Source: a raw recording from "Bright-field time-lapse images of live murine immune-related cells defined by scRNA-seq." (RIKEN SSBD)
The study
The depositors filmed single live mouse cells, then isolated them with an automated cell picker and profiled them by single-cell RNA sequencing, which gave each cell its type. One set covers three cell lines (T cell, leukemia, hematopoietic progenitor); the other covers primary peripheral blood mononuclear cells (CD4+ T, CD8+ T and B cells).

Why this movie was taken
It is one of many recordings in a collection pairing label-free movies with sequencing-defined identity, and was not chosen for any event. It shows one primary blood B cell. No treatment, stimulus or control is recorded; medium, temperature and substrate are unknown. Greyscale bright field, Nikon Ti2-E, 20x objective, one focal plane; there is no reporter, and brightness is optical contrast that depends on focus. 30 frames, 1 min apart, 0 to 29 min. The crop is 32 x 32 µm, enlarged 4x from 100 x 100 px (0.08 µm per pixel as shown), with fixed contrast and no frames dropped or averaged. It appears to be re-centred on the cell in each frame (inferred), so travel cannot be read from its position.

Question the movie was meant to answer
What do the outline, size, internal texture and optical contrast of this cell look like over 29 min, and do any of them change?

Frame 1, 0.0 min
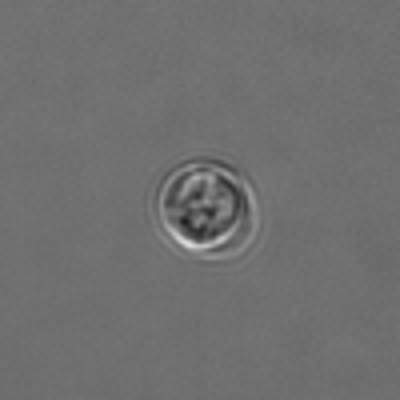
This resting-sized blood B cell is mostly nucleus: in small lymphocytes a compact nucleus rich in clumped heterochromatin is wrapped in a thin rim of cytoplasm holding a few mitochondria, ribosomes and a little endomembrane. An actin cortex under the plasma membrane, tied to it by ERM proteins, normally keeps the cell round. Local actin polymerisation can push out a thin protrusion, while loss of cortex attachment lets internal pressure raise a bleb, and ion pumps hold volume steady. With no recorded stimulus, the movie asks whether this balance holds over 29 minutes.

At the start, the cell has a sharply bounded, round main body about 7 µm across, whose coarse mottling probably comes from condensed chromatin with some overlying organelles. A pale crescent about 1 µm deep lies along one flank, but it is probably not a protrusion. Its outer edge follows a second circle of about the same size, shifted by about 1.4 µm, and the surrounding medium looks smoother than a single exposure should. Both fit an average of two exposures, as when overlapping tiles are blended into a mosaic (PMC5504007), with the cell shifting between them. A broad bleb or a second cell cannot yet be excluded from one frame. The intact outline gives no sign of lysis, though viability cannot be established.

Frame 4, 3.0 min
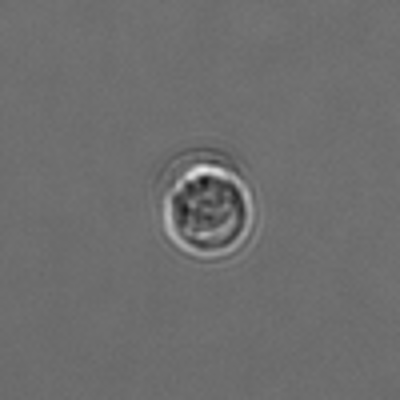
The B cell most likely stays round and shifts its position between two exposures merged in each frame, so the apparent exchange of contents between two lobes is not a real shape change. At 1 min two outlines of similar size cross each other, about 2.4 µm apart, giving a false length of more than 9 µm with notches where they meet. The inner arcs run on through the overlap, as two superimposed images would but two joined lobes would not. By 2 min the second image carries most of the texture because it supplies a growing share of the average, not because a nucleus has moved. At 3 min it dominates, and the first image remains as a shallow crescent on the opposite flank.

The grain of the empty medium supports this: it is lowest around 2 to 3 min, at about 0.7 of a single exposure's, as expected for two nearly equal shares. Another B cell in the collection shows the same exchange of two complete round images. Two real cells are harder to reconcile with the changing grain. A loosely held cell could wander 2 µm by thermal motion in about 15 seconds or more, or be carried by flow. The sharp outlines still argue against lysis.

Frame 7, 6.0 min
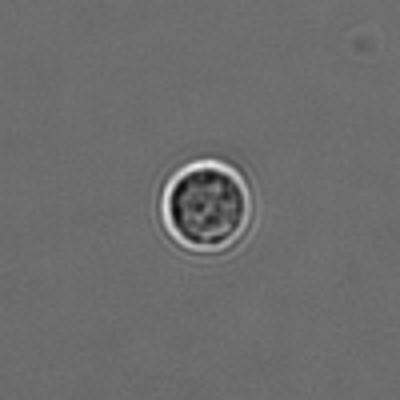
The B cell keeps a single, nearly spherical body while it probably drifts, and its second image fades and comes to overlap the first. At 4 min the crescent is the weaker image, about 1.5 µm from the main one; by 5 min the two nearly coincide, leaving a slightly uneven outline, and at 6 min the outline is almost circular. No bleb needs to have retracted. The grain of the medium keeps rising, so one exposure supplies a growing share of each frame, as expected if the cell is crossing a seam between tiles.

A speck outside the cell shifts by about 7 to 9 µm per minute relative to it, which fits a cell being carried that far, although the speck could itself be moving. A lymphocyte that crawled this fast would normally elongate behind a leading edge, and none is visible, so flow, rolling or stage drift is more likely than active migration.

The main body stays about 7 µm across, giving no sign of swelling or shrinkage. The pale internal arc at 4 min is probably an edge of the weaker image, and its loss follows the overlap; the remaining mottling rearranges because the cell turns, its contents shift, or the two exposures mix. The sharp, strongly contrasted cell still argues against lysis.

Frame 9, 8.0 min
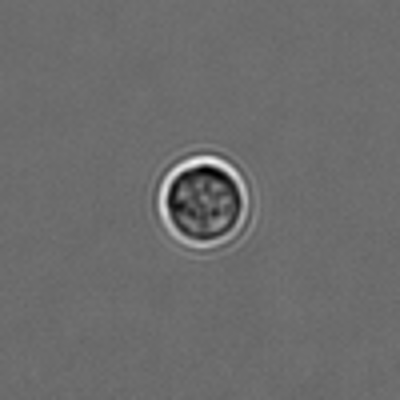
The B cell holds its rounded shape, with cortical tension apparently balancing internal pressure. Its main body stays about 7 µm across and nearly circular, with no sustained change in size. At 7 min a faint, shallow arc lies just outside one flank, but it is gone at 8 min. This is most likely the cell's own weak second image from a blended exposure, on the same side as the crescent at 4 min and fainter because that exposure now supplies only about a fifth of the average. At 8 min the two images nearly coincide, so no arc shows. No bleb or membrane fold is needed to explain it.

The internal mottling keeps rearranging, and by 8 min a darker, more continuous rim surrounds it. The darker rim fits the better overlap of the two images and the growing share of one exposure, with focus contributing, so it is not evidence of chromatin condensing. The nucleus and organelles are probably also turning or shifting, perhaps as the whole cell rolls.

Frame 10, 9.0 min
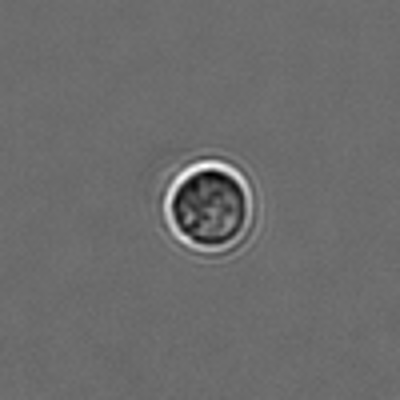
The B cell keeps its main body round and about 7 µm across, so cortical tension and volume still appear steady. A very faint, shallow arc lies just outside one flank, and a small nick interrupts the dark rim farther round the same side. The arc recurs on the side where it appeared at 7 min, as expected if a second exposure still supplies roughly a sixth of the image and caught the cell slightly displaced. The nick may mark where that faint image crosses the main rim. A true membrane fold cannot be excluded, but the step in the outline is only about 0.15 µm, well under one camera pixel.

The mottling has again rearranged within a minute, too thoroughly to match individual spots between frames. This fits rolling of the cell or turning of its nucleus and organelles better than a lasting change in chromatin, with the blended exposures adding some confusion. The constant size and strong contrast still argue against swelling or lysis.

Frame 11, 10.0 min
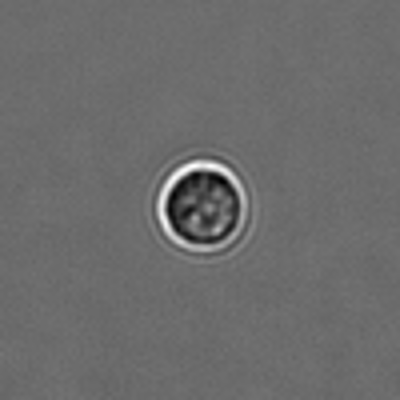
The B cell shows a smooth surface with an almost perfectly circular outline, still about 7 µm across. The nick in its rim and the faint arc beside that flank have both gone within the minute. Their joint loss fits the weak second image falling back behind the main one, so it need not mean that a bleb was drawn in or a fold flattened. With most of the image now coming from one exposure, the smooth outline is better evidence than before that the cortex holds the cell round.

The interior has reshuffled again, with a short dark bar and several paler patches where the texture was finer a minute ago. Nucleus and organelles probably keep turning inside a steady shell, or with the whole cell. The unchanged diameter and unbroken rim suggest that volume control and membrane integrity are holding.

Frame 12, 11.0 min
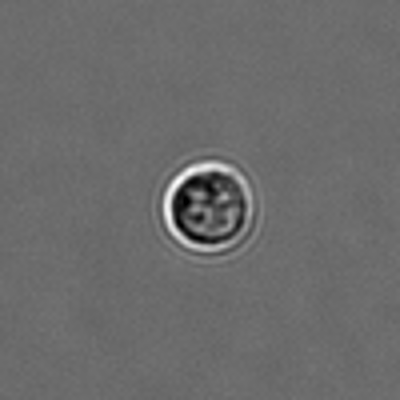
The B cell keeps its size and nearly round shape while its contents rearrange again, so movement inside or of the whole cell continues without a lobe forming. The interior is now coarser: dark patches crowd toward one flank and meet in an irregular cross between paler areas, where a short bar and finer patches lay a minute ago. The nucleus has probably turned, bringing different chromatin clumps and overlying organelles into the focal plane. A slight focus change could sharpen the contrast too, so this does not show that chromatin has condensed.

The outline is a little less regular than at 10 min, with a faint flattening and shoulder on one side, but no separate arc or bleb lies outside it. This may be a small ripple in the cortex, though it is close to the minute-to-minute variation. The unchanged diameter of about 7 µm and continuous boundary again give no sign of swelling or rupture.

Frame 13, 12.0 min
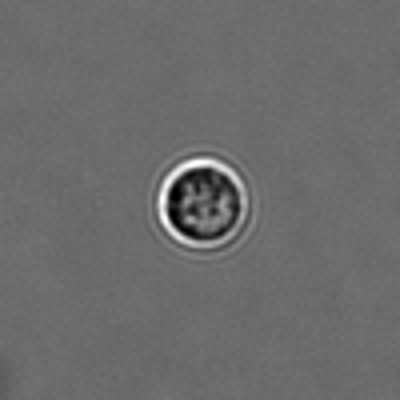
The B cell keeps its size and round form while its contents rearrange less completely than in some earlier minutes. The irregular dark cross has broken into smaller patches separated by paler areas, but the darkest zone still lies against the same flank, and two dark spots on the far side of the centre roughly match a strong and a weak one seen a minute ago. If these are the same structures, the nucleus and organelles shifted or turned only modestly, since a large roll of the whole cell would probably have carried them all away. Chance resemblance or a small focus change remains possible, and chromatin cannot be told from overlying organelles here.

The outline is a little more regular, with just a slight corner remaining near the earlier shoulder and no bleb outside it. The cortex is probably still under even tension, and the steady diameter of about 7 µm again suggests stable volume.

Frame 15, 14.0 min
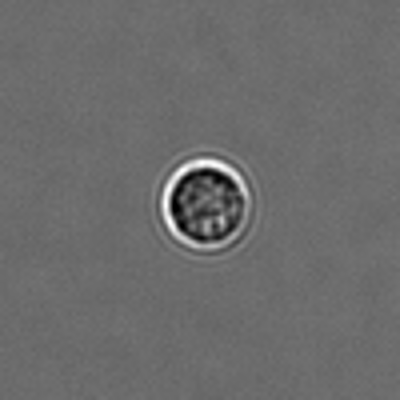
The B cell stays round and about 7 µm across while its interior keeps reorganising, so contents move inside a shell of steady size. The broad dark zone against one flank thins by 13 min, and by 14 min finer mottling occupies the centre, with a dark band and several pale patches toward one side. A dark spot off the centre may persist throughout, shifting by about 1 µm in the last minute, but its partner from 12 min cannot be followed. That leaves only weak support for the modest turning suggested earlier; rolling or a small focus change could also reshuffle the pattern.

At 13 min the slight shoulder in the outline remains; by 14 min it has smoothed, and a small nick interrupts the rim farther round, with a slight step in the boundary there. No second outline lies beside it, unlike the irregularity at 9 min, so a local membrane fold or lift is possible. The step is only about 0.15 µm, however, close to the variation between frames and on the flank where the halo is faintest. No bleb projects from it, and nothing suggests swelling or lysis.

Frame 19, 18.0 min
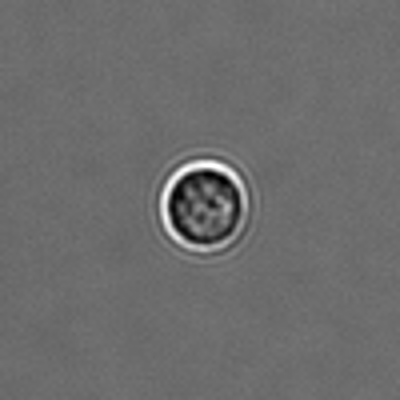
The B cell remains a round, roughly 7 µm body for four more minutes, with no lobe, so cortical tension and volume control still appear to balance. The distinct nick seen at 14 min is not visible at 15 min. A slight shoulder or flattening on that side at 16 to 17 min has evened out by 18 min. These steps are about 0.15 µm, less than one camera pixel, so brief membrane folds and ordinary optical variation cannot be told apart.

The interior still reorganises, but one dark structure may be traceable: part of a central figure at 15 min, a hook at 16 min, then a compact spot that lies farther from the centre at 17 min and about 1 µm closer in at 18 min. If it is one chromatin clump or organelle, the nucleus or cell is turning modestly, although its changing form keeps that uncertain. The texture softens at 15 to 16 min, then regains contrast with a darker rim; this reversal points to focus or rotation rather than chromatin condensation.

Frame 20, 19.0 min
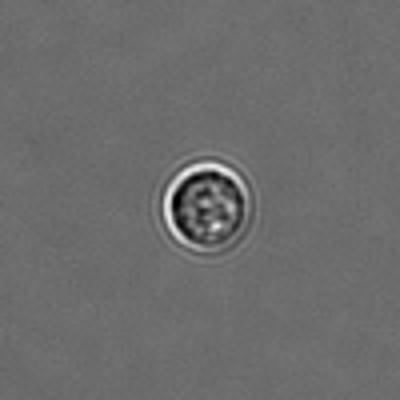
The B cell reshuffles its contents again while keeping its round, roughly 7 µm body, so volume control still appears steady. The compact dark spot followed tentatively to 18 min can no longer be identified: several dark patches now surround a pale centre. The possible track therefore ends, weakening the case for modest turning, although a pale patch near one flank lies in about the same place in both frames. Internal shifting could leave that patch behind, but so could chance resemblance after a roll.

A small, strongly bright spot, under 1 µm across, has appeared off-centre. It may be a refractile granule or a surface fold brought into view, or a gap between chromatin clumps acting as a tiny lens. The dark rim has thinned on that side and stays thick opposite, probably because the cell tilted or its contents shifted, though focus could contribute. A slight unevenness marks the outline elsewhere, but no bleb projects and the boundary remains continuous.

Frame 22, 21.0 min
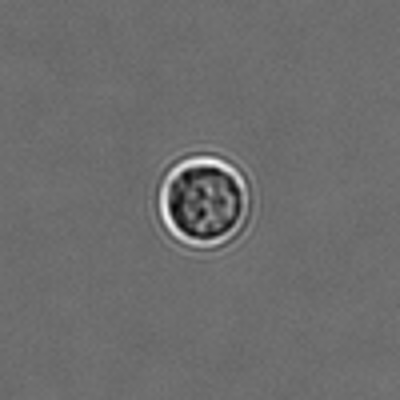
The B cell keeps its round, roughly 7 µm body while its contents turn over again, so tension and volume still appear balanced. The strongly bright spot of 19 min is gone by 20 min, when the texture is softer and the dark rim more even all round. Such a brief appearance suits a chance lens-like alignment of chromatin and organelles, or a granule carried out of the focal plane, better than a lasting surface structure. The thinned rim evens out just as quickly, as expected of a small tilt or focus change.

By 21 min several compact dark spots lie around the centre, and on one flank the dark rim gives way to a mottled, paler patch with dark material set slightly inward. The nucleus may have shifted to leave a thin pocket of cytoplasm there, or the membrane may be folded. The outline does not bulge at this patch, so it is not a clear bleb.

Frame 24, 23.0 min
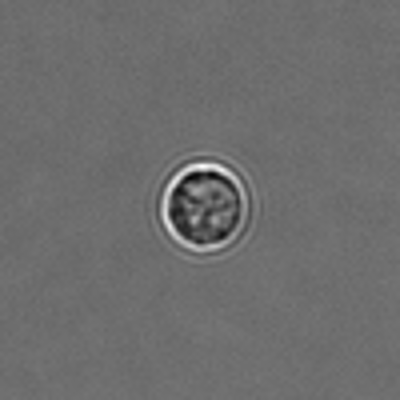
The B cell keeps turning over its contents inside a closed, roughly 7 µm body, with no lobe or bleb, so cortical tension and volume control still appear to hold. By 22 min dark clumps crowd toward the flank that carried the mottled patch, and a small bright spot lies on the other side of the centre. By 23 min that spot is gone, and a branching dark figure separates several paler areas. The nucleus and organelles have probably turned again, alone or with the whole cell, but no single clump can be followed with confidence.

The rim thins and the texture becomes finer at 22 min, then the rim thickens again; such a quick reversal suggests a small tilt or focus change, not altered chromatin. The outline at 23 min is slightly uneven, with faint corners at two opposite ends, perhaps a mild cortical ripple. The mottled patch does not grow into a protrusion, which favours shifted contents or a shallow fold over an early bleb.

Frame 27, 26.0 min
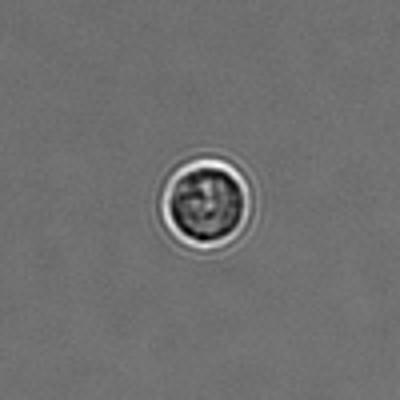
The B cell keeps its round, roughly 7 µm body while the internal pattern is replaced at every minute, so volume control still holds and no lobe forms. Two dark clumps beside a pale chevron at 24 min give way to a branching dark figure at 25 min, then to a short bar reaching in from one flank, with bright spots near the centre, at 26 min.

No motor activity is needed to explain this. A free sphere this size in watery medium would turn by roughly 40 degrees about each axis in a minute through thermal motion alone, enough to bring different chromatin and organelles into focus. Whether the cell is that loosely attached is unknown, and internal turning remains possible.

The outline becomes slightly angular at 25 min. At 26 min a pale patch interrupts the dark rim near the bar, perhaps a shallow fold or cytoplasmic pocket, but no bleb projects there.

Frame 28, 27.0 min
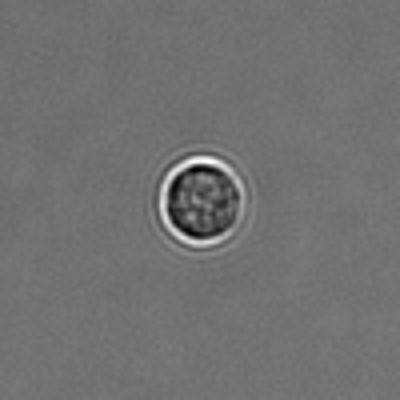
The B cell replaces its internal pattern once more within its round, roughly 7 µm body, with no lobe or bleb, so volume and cortical tension still appear steady. The dark bar and the bright spots near the centre are gone, and finer, softer mottling fills the interior. The pale gap in the rim has also closed without bulging, so the fold or cytoplasmic pocket there has flattened or been carried out of view.

The rim is now weak on nearly the opposite flank, where two dark patches sit at or just inside a slightly flattened edge. Turning the old gap that far within the focal plane would be much more than a typical thermal step, so this is not the same part of the cell. It is the flank where the rim and halo have been faintest through most of the recent frames, an asymmetry that another B cell filmed the same way shares, so much of the weakness is probably optical. An off-centre nucleus, leaving thinner, organelle-poor cytoplasm there, or a slight tilt may add to it.

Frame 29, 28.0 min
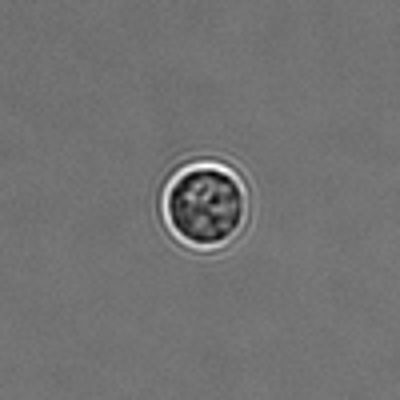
The B cell restores an even rim and a nearly circular outline within a minute, still about 7 µm across, so cortical tension and volume remain steady. The two dark patches at the flattened flank are gone and a thin, continuous dark rim replaces them. The weak rim was therefore as short-lived as the one at 19 min, which favours a small tilt or shift of contents over a lasting thin pocket of cytoplasm. The bright outer edge stays fainter on that flank in both frames, however. If the cell is turning freely, a feature that stays put may come from uneven illumination rather than from the cell.

The interior coarsens again, with a compact dark clump off-centre and a short dark bar between pale bands. None can be matched securely to the finer mottling of a minute ago, so rotation is still the likeliest cause, with focus contributing, and chromatin condensation need not be invoked.

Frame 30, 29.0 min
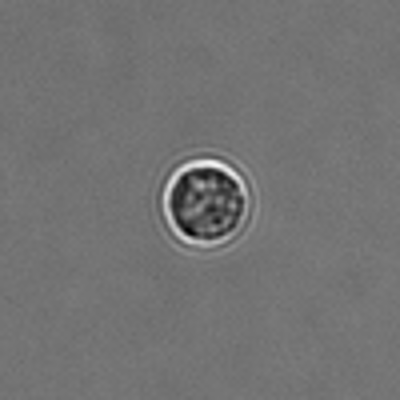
The B cell ends the recording as a closed, roughly 7 µm body, with a small new irregularity at its surface. A slight step interrupts the rim on the flank with the fainter bright edge, and the boundary below it sits perhaps 0.2 µm farther out. It lies on the same flank as the nick at 14 min, so a shallow membrane fold or slight lift is possible. The step is less than one camera pixel and only a little above the usual variation, so it is too small to call a bleb, and no later frame can show whether it closes. The bright edge stays fainter on that flank while the interior changes, which still favours uneven illumination.

Inside, a pale diagonal band and a compact dark spot replace the previous pattern, and dark material thickens the rim on the opposite flank, probably through further turning of the contents or whole cell.

Over 29 minutes, the cell shows no clear change of shape: the early two-lobed appearance came from two displaced images of one round cell, size held, and the shifting texture gives no evidence of activation, chromatin condensation or lysis.

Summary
A small blood B cell is mostly compact nucleus in a thin rim of cytoplasm. An actin cortex normally keeps it round against internal pressure, and ion pumps hold its volume. This cell probably stayed round throughout. The crescent at 0 min, the two lobes at 1 to 2 min, the opposite crescent at 3 to 4 min and the faint arcs at 7 and 9 min are best read as two displaced images of one cell. The early frames average two exposures, probably overlapping mosaic tiles (blending of tiles is described in PMC5504007). The shares pass through equality at 2 to 3 min, and one exposure supplies nearly everything by about 13 min.

The closed, nearly round body measured about 6 µm at its dark-to-bright edge, or about 7 µm with the bright fringe. Small rim nicks at 14 and 29 min, about 0.2 µm or less, were near the limit of detection. The interior kept rearranging, probably because the cell or its contents turned. Nothing suggested blebbing, lysis, swelling or division.

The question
The movie answers it partly. Outline: no real change is established, because the apparent change at 0 to 5 min is explained by merged exposures. Size: from 5 to 29 min the diameter varied by only a few per cent, but one plane gives diameter, not volume. Texture: it changed almost every minute without a clear trend (compare 14, 23 and 29 min); before about 10 min merged exposures add to this. Contrast: the thin edge at 0 min became a bright halo with a dark rim by 9 min, mostly as one exposure took over. The halo was about a fifth weaker in the last ten minutes than at its peak and dipped briefly at 22 min, which fits focus. One flank stayed fainter, as it did in another B cell filmed the same way, so that asymmetry is probably optical. The frames cannot show whether any feature is typical of B cells.

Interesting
1. The cell may have been carried some 7 µm per minute between 2 and 12 min. The changing mix of exposures implies this, and a passing speck shifted 7 to 9 µm per minute relative to the cell. With no leading edge or tail, unlike a CD8+ T cell in the same collection, passive drift or rolling seems likelier than crawling. My confidence is moderate for the movement and low for its cause. Raw tiles with stage coordinates, and fixed beads beside the cells, would test both.

2. The double images mimic a bleb exchanging contents with the cell body. I am confident of this reading: the grain of the empty medium falls to about 0.7 of its single-exposure level when the images are equally strong, and another B cell shows two whole round images trading places. The unmerged tiles would settle it.

3. The near-complete renewal of texture each minute could be passive rolling or active turning of the nucleus. Rotating one frame within the image plane barely improves its match to the next beyond chance, whereas another B cell could often be matched that way. I therefore favour rolling out of the plane, with moderate confidence. Imaging every second with surface beads and a DNA dye would show which part turns; fixed or ATP-depleted cells would show how much is passive.

